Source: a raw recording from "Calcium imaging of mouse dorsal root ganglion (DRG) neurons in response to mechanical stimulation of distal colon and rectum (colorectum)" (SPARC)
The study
The authors remove the mouse colorectum with its spinal nerves and DRGs still attached, keep them in warm Krebs solution, stimulate the colorectum mechanically (distension, mucosal shear) and then chemically, and image the ganglia to find which neurons respond and where they lie.

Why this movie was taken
It is one of many recordings made to survey responses ganglion by ganglion, not chosen for what it shows. It films the L1 DRG of mouse 20200124 (female, 14.8 weeks, saline group). VGLUT2 sensory neurons express GCaMP6f (brighter when calcium rises); only a small share of them serve the colon. The stimulus, inferred from the file name, is probably graded colorectal distension (15 to 60 mmHg); onset times are not recorded. Top: widefield fluorescence, reduced in size. Bottom: the same field, aligned, showing each spot's rise over baseline relative to its surroundings (black none, white 4%), lightly smoothed in space and time. It hides whole-field changes; focus shifts, movement, debris or dust can light it up. 175 frames, one kept in 12, cover about 35 s (timed from this mouse's other recordings), so brief events can be missed. Scale unknown.

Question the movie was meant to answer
Do any neurons in this ganglion change their calcium signal during the recording, and if so, which, when and for how long?

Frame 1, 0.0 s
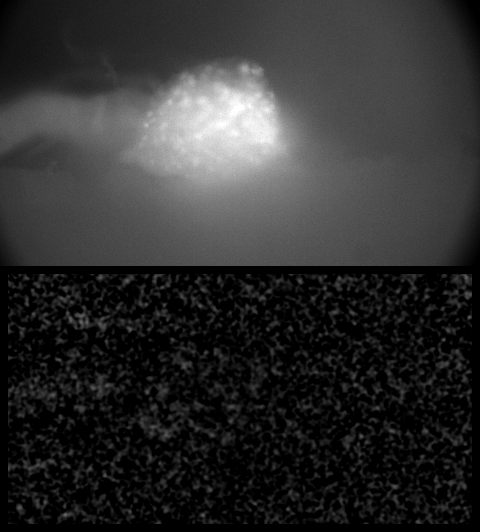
The L1 dorsal root ganglion packs the cell bodies of sensory neurons into one compact mass, where rounded GCaMP6f-filled somata stand out singly along the margins and blur together in the thick centre. The dimmer cord leaving one side is a nerve or root carrying their axons; the frame cannot say which. Each neuron is pseudounipolar: one axon branch runs to peripheral tissue and the other to the spinal cord. When an ending in the colon wall is stretched, mechanically gated channels depolarise it and spikes travel along the axon. Spikes that invade the soma open voltage-gated calcium channels, and GCaMP6f brightens within a fraction of a second and fades more slowly. Distension, if that is the stimulus, should therefore light only the few neurons serving the colon, with low-threshold cells joining before high-threshold ones.

At the start the ganglion looks quiet. The brightness of its somata reflects indicator content, resting calcium and overlapping cells, not firing. In the change map no compact, soma-sized spot rises above the background grain. The faint, diffuse patches over the lower ganglion and the nerve are too weak and shapeless to assign to neurons, and slight tissue movement could produce them. Ongoing firing at a steady rate would be hidden in the baseline.

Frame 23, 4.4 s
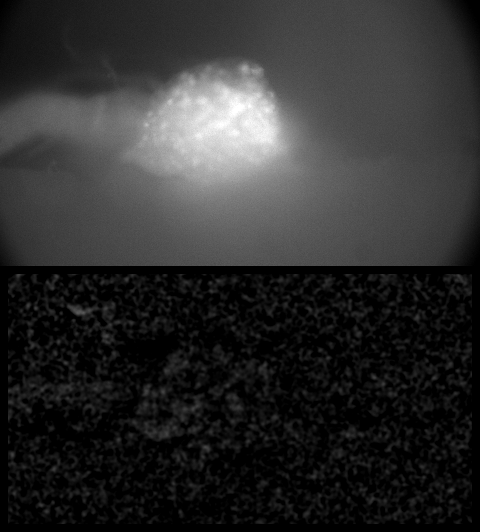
The ganglion stays quiet over these 4.4 s: no neuron shows a calcium rise. A soma invaded by a spike train should appear as a compact spot that climbs quickly and decays over a second or so, and none does, either along the margin, where single cells are easiest to see, or in the crowded centre. If the colon is already being stretched, its endings are not driving any resolvable L1 cell hard enough to detect. More probably distension has not begun, or is below threshold. Single spikes could still be missed.

The weak haze over the lower ganglion and the nerve has persisted since the start without a clear onset or decay. Its spread across many cells and axons together argues against selective firing, and its steadiness, with the ganglion's own brightness nearly constant to about 4 s, argues against bleaching. It probably reflects where the tissue sits relative to the focus and the light rather than calcium. The strongest change follows a loose thread outside the ganglion, flickering and changing shape, so it is probably a strand of connective tissue swaying in the bath.

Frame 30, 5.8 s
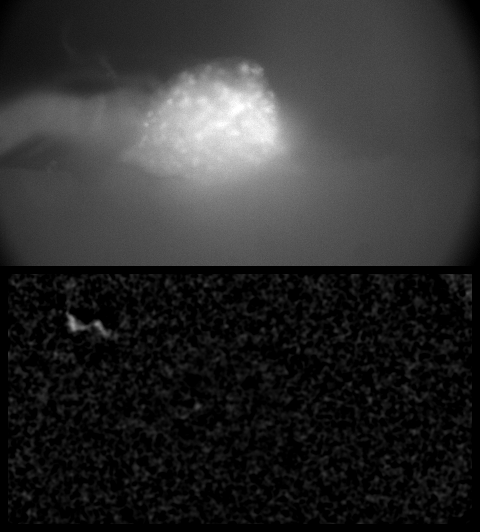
The ganglion as a whole is disturbed between about 4.6 and 5.4 s, and no neuron responds to it. Its margins and centre shift together by a small fraction of a soma's width, first one way and then the other, while its brightness falls by about 1% and the somata soften slightly. Many neurons would not all fall silent within a second, so a movement or focus change explains this better than calcium. A pull along the nerve as the colon begins to be distended could cause it, as could bath flow.

The haze over the lower ganglion and nerve fades in the same second, leaving one small spot in the lower central cell mass standing alone by 5.8 s. This is not a new response: the spot was already there inside the haze, about as strong, from the first second. It may be one brighter soma whose signal depends on tissue position, and nothing in its course marks the start of firing. The strand outside the ganglion changes shape with the disturbance.

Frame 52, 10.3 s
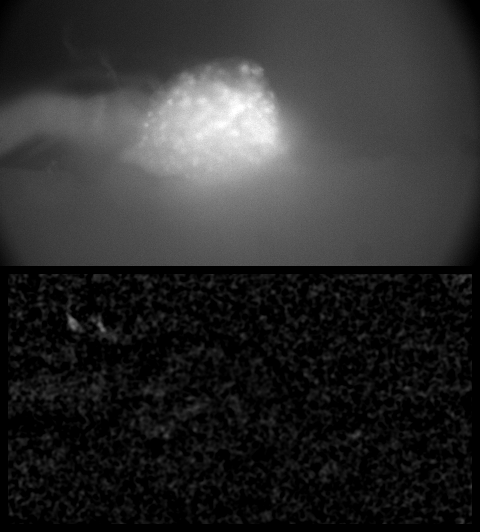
No neuron in the ganglion shows a calcium rise by 10.3 s. The small spot in the lower central cell mass is merely swallowed again as the haze rebuilds around it; it fluctuates near the level it has had since the start and never climbs. A soma driven by continuing spikes should have brightened further as calcium accumulated, so this is a standing difference in brightness, though one or two spikes cannot be excluded.

The tissue is meanwhile creeping back from the disturbance at about 4.7 s. The ganglion regains more than half of its lost brightness between 7 and 10.1 s, the somata look slightly crisper, and the haze over nerve and lower ganglion returns with them. Axons and many unrelated somata change together, without any cell leading, which supports position or focus as the cause. If this was a first, gentle distension, its L1 afferents were either not recruited or fired too little to detect here.

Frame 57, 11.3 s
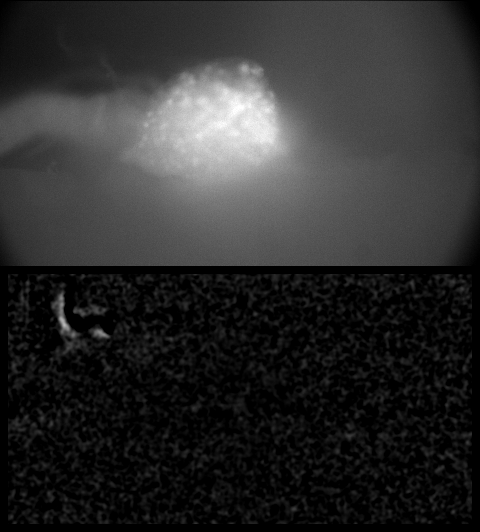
The ganglion's neurons remain without a resolvable calcium response, but the tissue around them moves. Between 10.9 and 11.3 s the haze over the nerve and lower ganglion fades almost completely, just as the strand outside the ganglion swings to a new position and gives its strongest signal so far. Many somata and axons would hardly fall silent together at the moment a loose strand moves, so this coincidence strengthens the movement or focus explanation; the somata also look slightly softer again.

A faint patch remains in the centre-right of the cell mass as the haze clears, but it is broad, barely above the grain and not growing, so no neuron can be assigned to it.

The jolt could be a pull passed along the attached nerve as the colon is distended, or simply bath flow; the frames cannot separate these. If it marks distension, any recruited colonic afferents have not yet produced a detectable rise here.

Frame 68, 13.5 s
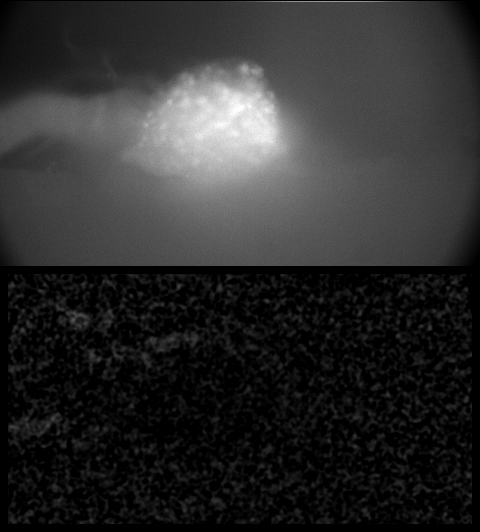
The ganglion's neurons still show no resolvable calcium response, and the faint patch left in the centre-right of the cell mass at 11.3 s has gone without growing. The interior of the mass, where most somata lie, stays at background.

The tissue instead holds the displaced position it took near 11.1 s. The ganglion stays evenly about 2.5% dimmer than at the start, a plateau rather than a decay, and the somata stay soft. The strand's strong signal disappears abruptly between 11.7 and 12.1 s, probably because it swung back. A patch lies along the nerve's lower border by 11.7 s, and from about 12.5 s a weak band follows the ganglion's upper margin on the nerve side. The band is longer than a soma and waxes and wanes, without the fast rise and smooth decay of a spike-driven transient. A sustained shift of ganglion and nerve probably moves bright tissue across these edges. A few weakly firing marginal neurons cannot be ruled out, but no single cell leads.

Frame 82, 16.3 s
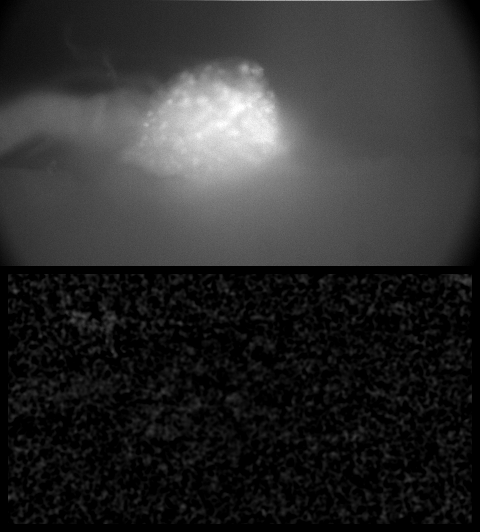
The ganglion's neurons still give no resolvable calcium response through 16.3 s, and the tissue now springs back from the position it has held for about 5 s. The band along the upper margin is strongest near 13.9 s, then spreads and weakens unevenly. Between 15.9 and 16.3 s the band and the patch along the nerve's lower border are lost together, the ganglion regains more than 1% of its brightness, and the somata sharpen. Recruited somata would each hold their place and decay at their own pace, so this shared, abrupt change marks the end of a displacement. A hold of about 5 s that starts and stops sharply looks imposed from outside, perhaps one distension step, rather than like drifting tissue.

The weak haze over nerve and lower ganglion returns at once. Within it, a faint patch near the centre-right of the cell mass comes back, as it should if its strength depends on tissue position; it does not exceed its earlier level, so it is no evidence of firing.

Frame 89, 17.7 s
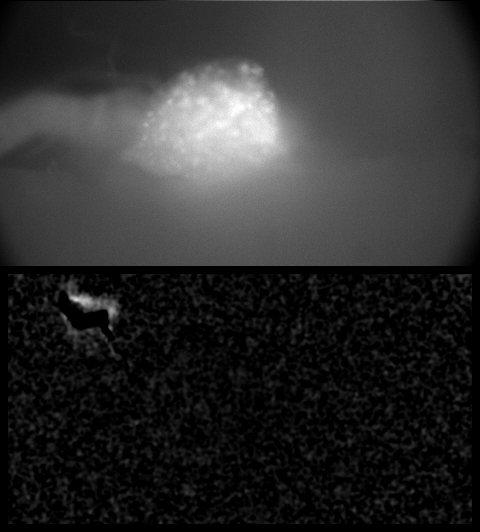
The ganglion's neurons still show no resolvable calcium response, but the tissue is being displaced again. The weak patches within the haze around 16.5 s hold no more than their earlier level, and all sink toward the grain by 17.7 s.

The strand outside the ganglion shifts abruptly between 17.3 and 17.5 s and further by 17.7 s, leaving a dark gap where it lay before. As it moves, the haze fades, the ganglion dims by about 1%, and the somata soften slightly, repeating the 11.1 s event. Displacements have now begun near 4.7, 11.1 and 17.6 s, about 6.5 s apart, and the second was held for about 5 s before a release of about 1.5 s. Earlier work with this kind of preparation distended the colorectum at 15, 30, 45 and 60 mmHg for 5 s each (PMC6513768), so these are probably successive distension steps tugging the ganglion through its nerve. If so, this third step would be 45 mmHg, and it has not yet driven a detectable L1 soma.

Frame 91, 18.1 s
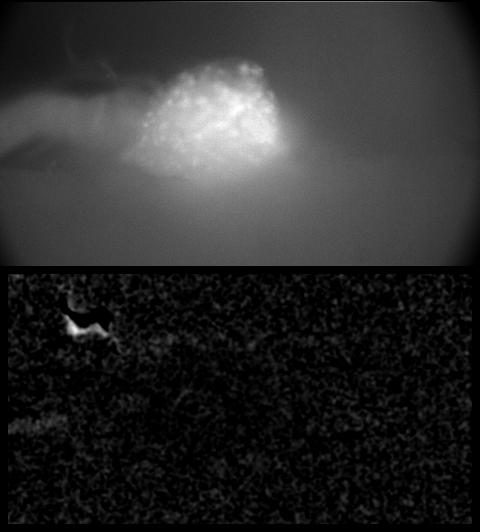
The ganglion's neurons still give no resolvable calcium response, while the tissue continues the movement that began near 17.5 s. The ganglion keeps dimming to 18.1 s and the somata soften. The strand outside swings toward the nerve: its signal on the far side fades by 17.9 s as a new band brightens on the nerve side, and that band persists at 18.1 s. A weak patch appears along the nerve's lower border at 17.9 s and remains, and by 18.1 s a fainter, broken band lies near the ganglion's upper margin on the nerve side.

The same two edges lit up after the 11.1 s displacement. Their return fits nerve and ganglion being pulled in a similar way again, rather than marginal neurons or axons firing. If colonic stretch is doing the pulling, strongly driven afferents should brighten within these first tenths of a second, yet no soma-sized spot leads or outlasts the edges. A thin streak within the cell mass at 18.1 s is too faint and elongated to be a responding soma.

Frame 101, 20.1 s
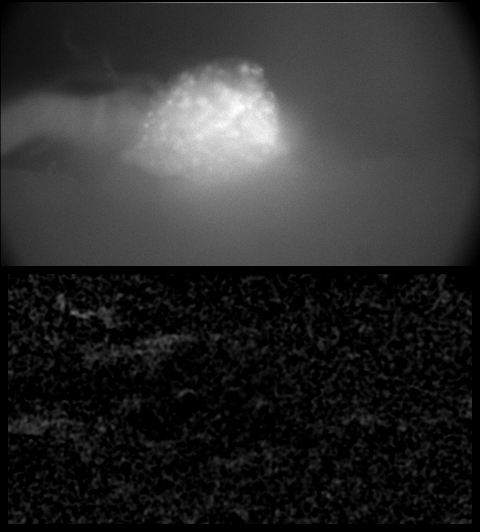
The ganglion's neurons still give no convincing calcium response by 20.1 s, while nerve and ganglion settle further into the displaced position. The ganglion remains about 3% dimmer than at the start, and the tissue shifts farther than in the hold that began at 11.1 s, as a stronger distension step would pull it. The strand's strong signal collapses by 18.5 s as it swings back, yet the patch along the nerve's lower border persists. From about 19.1 s the band on the ganglion's upper margin strengthens and lengthens along the nerve's upper border. This gradual growth follows the tissue's outline, so it more probably reflects the lasting shift than recruited somata.

The thin streak seen at 18.1 s recurs as a small arc in the nerve-side half of the cell mass, clearest from 19.5 to 20.1 s. A firing neuron should brighten across its cytoplasm, whereas this stays a thin crescent, and other recordings of this ganglion show one in the same place when the tissue is displaced. It is therefore probably a speck fixed in the optics.

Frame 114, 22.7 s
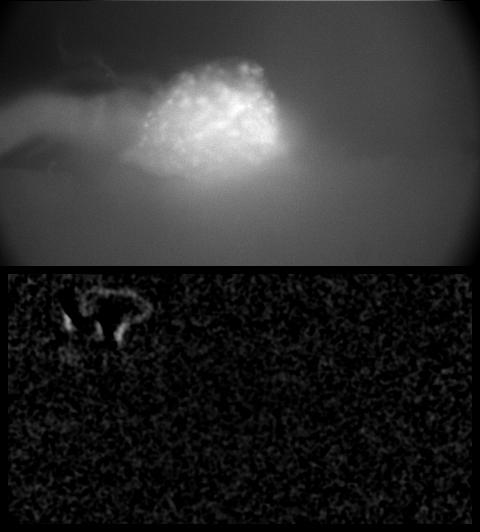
The ganglion's neurons still give no resolvable calcium response, and the displacement that lit the edges of nerve and ganglion now ends. The bands along the upper margin and the nerve's lower border persist to 22.3 s, then sink into the grain by 22.7 s, and the small arc in the cell mass goes with them. The ganglion starts to brighten again in the same moment, so the tissue is returning toward its earlier position, as it did near 16.1 s. This hold lasted about 5 s, like the one before it, which fits the end of a third distension step.

Through that whole hold no soma rose and decayed on its own. If the colon was distended, it recruited no L1 neuron strongly enough to resolve here.

The strand jumps far by 22.7 s as the pull is released. It also swung strongly around 20.9 to 21.3 s while both bands stayed, so its motion alone does not mark a shift of the ganglion.

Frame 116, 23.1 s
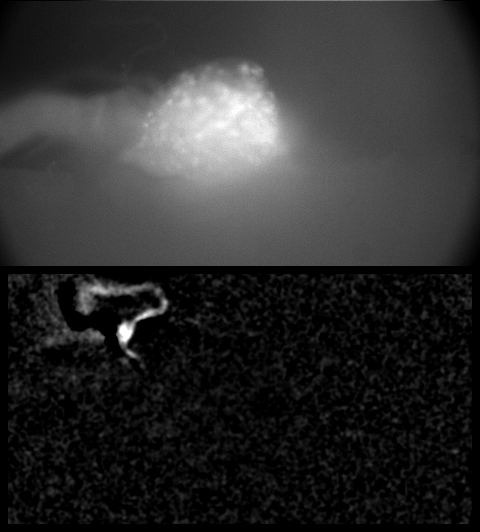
The ganglion's neurons stay silent as the tissue returns from its third displacement. No compact calcium rise appears along the margin or in the crowded interior, where the change map stays at background grain. If a distension step has just ended, stretch-driven endings should be falling silent, so new firing is not expected; an afferent excited by the colon's recoil could have appeared here, but none does within this first 0.4 s. The ganglion brightens slightly and the somata sharpen together, which again follows position rather than calcium.

The strand outside the ganglion is still moving. Between 22.7 and 23.1 s its loop extends toward the ganglion, and its lower end reaches the region where the nerve joins the cell mass. The brightest spot is compact, but it lies outside the ganglion, continuous with the strand, and shifts slightly with it, so it is probably a thicker or folded part of the strand rather than a soma. The edges of nerve and ganglion stay dark, as expected with the tissue back in place.

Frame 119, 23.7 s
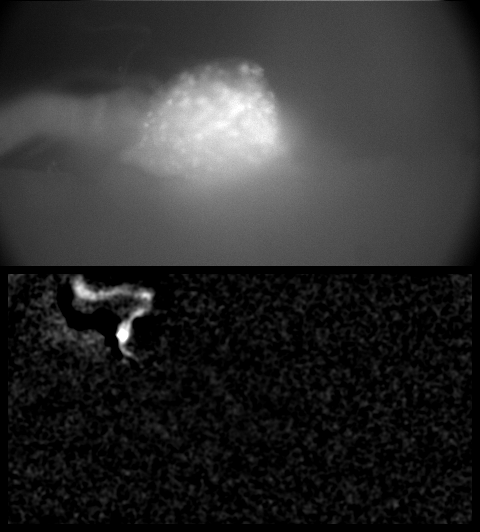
The ganglion's neurons remain silent during the pause after the third displacement. No soma carries a slowly decaying signal left over from the hold, and none shows a burst after it. In similar ganglia one action potential usually brightens GCaMP6f by more than 3% and the signal returns to baseline within 1 to 2 s (PMC6513768), so neurons that had fired briskly until 22.7 s should still be fading now. This makes strong recruitment unlikely, but leaves room for single spikes or colonic neurons lying too deep in the mass to resolve.

Only the strand outside the ganglion changes clearly. Its loop, which had reached toward the ganglion, draws back steadily from 23.3 to 23.7 s, while its compact bright part shifts only slightly. This slow return after a fast jump fits a slack fibre, perhaps held near its lower end, relaxing in the bath. A soma-sized brightening at the ganglion's nerve-side upper margin near 23.3 s lies where the strand's tip touches it and comes and goes with the strand, so it is not a neuron's response.

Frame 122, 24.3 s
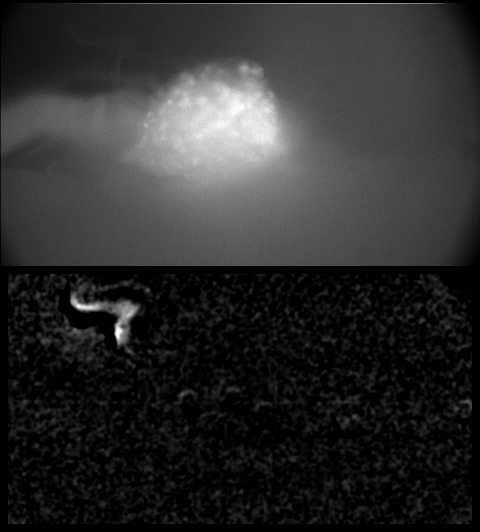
The ganglion is pulled out of place again between 24.1 and 24.3 s, and its neurons still give no convincing calcium response. The ganglion dims by about 1% in these frames. This displacement begins about 6.6 s after the one at 17.6 s and 1.5 s after the last release, so it keeps the timetable of the earlier ones; if they are distension steps, this is the fourth, probably 60 mmHg, which is well into the range regarded as noxious for the mouse colorectum. Afferents with high thresholds have their best chance of being recruited now.

Several thin crescents appear together in the cell mass at 24.3 s, barely above the grain. Neurons driven by spikes should brighten across their somata, whereas these arcs all face the same way, and a mark at the far edge of the field lights up well away from any neuron. They are probably specks fixed in the optics, exposed as alignment follows the moving tissue. The strand outside drops closer to the nerve over the same interval, as the pull takes hold.

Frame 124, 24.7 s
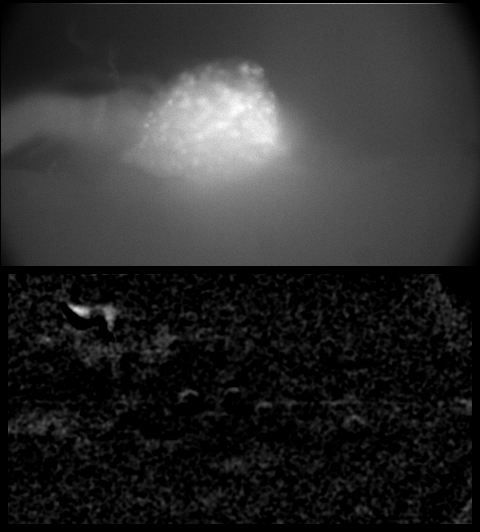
The ganglion and nerve are now displaced farther than before, and no neuron gives a resolvable calcium response in these first 0.5 s. The shift approaches half a soma's width, where the holds from 11.1 and 17.6 s were smaller in turn, and the ganglion dims more than in either. A displacement that grows from one step to the next is what graded distension should produce if the filling colon tugs the ganglion through its nerve. A patch along the nerve's lower border appears by 24.5 s and strengthens by 24.7 s, when weaker patches also line its upper border toward the ganglion's upper margin. The same edges lit in the two earlier holds. The strand outside is meanwhile drawing back toward its usual position.

The crescents in the cell mass persist without filling out into somata. A similar one lies in the empty bath beyond the ganglion, where there are no neurons, which confirms that they are specks in the optics. A weak patch just below the ganglion is too diffuse to be a soma.

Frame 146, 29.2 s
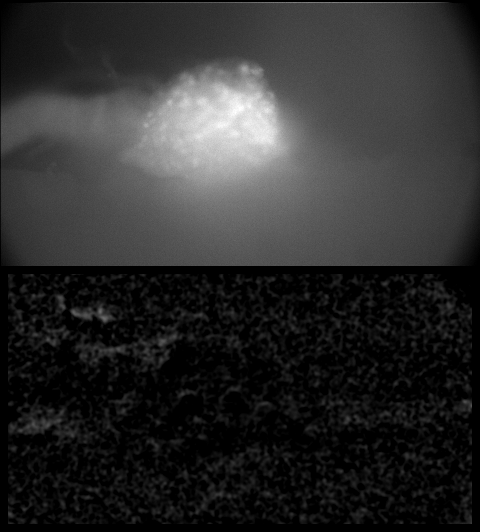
The ganglion's neurons give no resolvable calcium response between 24.7 and 29.2 s, although the tissue is held in its largest displacement, probably throughout the strongest distension step. The ganglion stays about 4% dimmer than at the start. The patches along both borders of the nerve persist to 28.4 s, and the upper one joins a band reaching the ganglion's nerve-side margin. A plateau of several seconds could in principle reflect sustained firing, but these bands follow tissue outlines and contain no soma that rises first or decays on its own. L1 serves the splanchnic pathway, where wide-range muscular stretch afferents are few and serosal and mesenteric endings need strong stretch (PMC6288476), so a small or absent response here is not surprising.

By 29.2 s the bands weaken, and the crescents in the cell mass nearly vanish together with the one in the empty bath. The ganglion begins to brighten. After a hold of about 5 s, as long as the previous ones, the tissue is starting back toward its earlier position. The strand stays near its usual place with a weakening signal.

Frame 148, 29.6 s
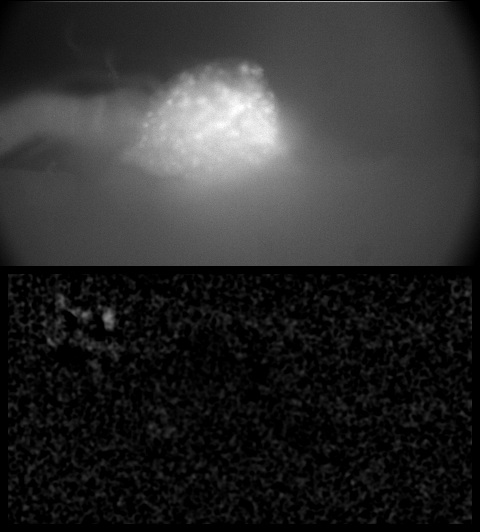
The ganglion's neurons still give no resolvable calcium response, while ganglion and nerve are released from the displaced position they had held for about 5 s. The patch along the nerve's lower border weakens by 29.4 s and is lost by 29.6 s. The band along the upper border shrinks away from the ganglion's margin over the same frames, the last crescents vanish, and the ganglion regains about 1.5% of its brightness. Tissue snapping back explains such a shared change better than many axons and somata falling silent within 0.4 s. The release comes about 6.7 s after the one at 22.7 s, so it ends a fourth step on the same timetable.

The strand outside moves too: its signal strengthens at 29.4 s, then breaks up, leaving a compact spot that belongs to the strand, not to a soma.

A faint patch at the ganglion's lower, nerve-side margin at 29.6 s lies where the haze was strongest at the start and between displacements, so it returns with tissue position rather than announcing a neuron.

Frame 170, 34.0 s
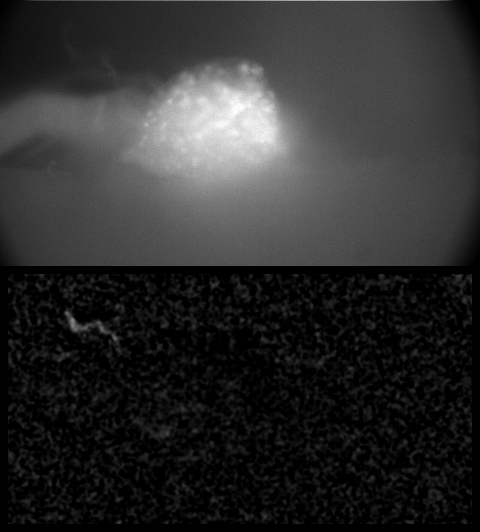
The ganglion's neurons show no convincing calcium response in this stretch, and the tissue rests. The patch at the ganglion's lower, nerve-side margin persists through 34.0 s, faint near 30.4 to 31.0 s and a little clearer from 31.8 s. Low-rate firing in a few neighbouring neurons could sustain such a signal. However, the patch is wider than a soma, ragged and barely above the grain, and the same region was raised at the start and in each pause between displacements, and dark while the tissue was held from 11.1, 17.6 and 24.3 s. It therefore follows tissue position, not firing.

A fifth displacement would have been due near 31 s, but the nerve's borders stay dark and the crescents do not return. The series seems to have ended after four, as a protocol of four distension steps should and as a free-running contraction or pump rhythm need not. The ganglion stays about 2% dimmer than at the start, probably from bleaching or incomplete return. The strand settles into a steady zigzag with no large swing. If these were distension steps, they recruited no L1 neuron that can be resolved here; weakly active or deep cells remain possible.

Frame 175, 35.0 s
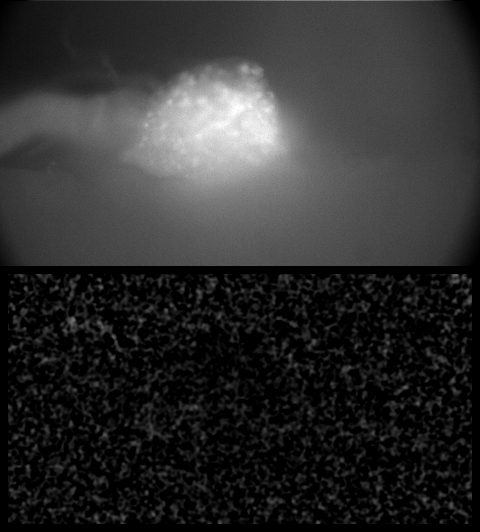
The ganglion's neurons end the recording without a resolvable calcium response. The weak patch at its lower, nerve-side margin persists to 34.8 s, ragged and wider than a soma, and by 35.0 s it barely stands out from the grain. That grain strengthens across the whole field in the last frame, including the empty bath, probably because smoothing has fewer frames to average there, so the patch's fading cannot be read as neurons falling silent. The strand outside keeps its shape with only small shifts, and its weaker signal at 35.0 s carries the same caution. No fifth displacement has followed the release near 29.4 s.

Over the 35 s, no L1 soma shows a convincing rise and decay, and tissue position or focus explains most changes. Four displacements, spaced like a graded distension series, probably mark the stimulus itself, so the colon was most likely stretched while the neurons stayed quiet. Either colonic afferents here were not recruited, or their firing was too weak, too brief or too deep to detect. One recording cannot show that they were insensitive to distension.

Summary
Each sensory neuron in the L1 ganglion has one axon branch to the periphery and one to the spinal cord. When the endings of the few colonic neurons are stretched hard enough, spikes should invade the soma, open calcium channels and brighten GCaMP6f quickly, with a decay over 1 to 2 s (PMC6513768). No soma showed that convincingly in 35 s. A small spot that stood out near 5.8 s had been there, equally bright, from the first second.

What the recording does show is probably the stimulus. The ganglion was displaced four times, starting near 4.7, 11.1, 17.6 and 24.3 s. Each of the last three holds lasted about 5 s, with releases at 16.1, 22.7 and 29.4 s; after the first, the ganglion crept back by about 10 s. The shift and the dimming grew from hold to hold (about 1.2, 2.5, 3.1 and 4.2% below the start). Haze, edge bands and the patch at the lower, nerve-side margin came and went with position. Crescents recur in the same places in other recordings of this ganglion, so they are specks in the optics.

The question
No neuron can be named as responding, so there is no onset or duration to give. In a check with added artificial brightenings, nearly all rises of 5% of local brightness stood out, about two thirds of those of 3%, and few of 1.5%. Local brightness includes out-of-focus glow, so a single spike, usually above 3% in the cell itself (PMC6513768), could be diluted below that limit. The recording therefore argues against strong firing in resolvable cells during any of the four holds. It cannot exclude single spikes, brief events between kept frames, steady firing hidden in the baseline, whole-field changes, or deep cells blurred by widefield imaging.

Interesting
1. The four displacements are probably the 15, 30, 45 and 60 mmHg steps, each 5 s in earlier work with this kind of preparation (PMC6513768), pulling the ganglion through its nerve. Two other distension recordings of this ganglion follow the same timetable, one about a second earlier, and a shear recording shows none. Confidence is high that they are tied to the stimulus, moderate for the pressures. Test: record pressure alongside the images, and repeat with the nerve slackened.

2. Silence at L1 may be real. L1 serves the splanchnic pathway, where wide-range muscular stretch afferents are few and serosal and mesenteric endings need strong stretch (PMC6288476); most colorectal afferents recorded through the pelvic nerve lay in L6 (PMC6513768). Confidence is low to moderate. Test: record L6 and L1 in one preparation, and trace colonic neurons beforehand so that their traces can be read individually.

3. Neurons serving other tissues also looked silent. Spontaneous activity in mouse ganglia rises more than fivefold after nerve injury (PMC11058805), so quiet in an uninjured ganglion is plausible. Confidence is moderate for strong bursts, low for single spikes. Test: stimulate the nerve electrically to confirm that somata can respond, then record a longer unstimulated baseline.

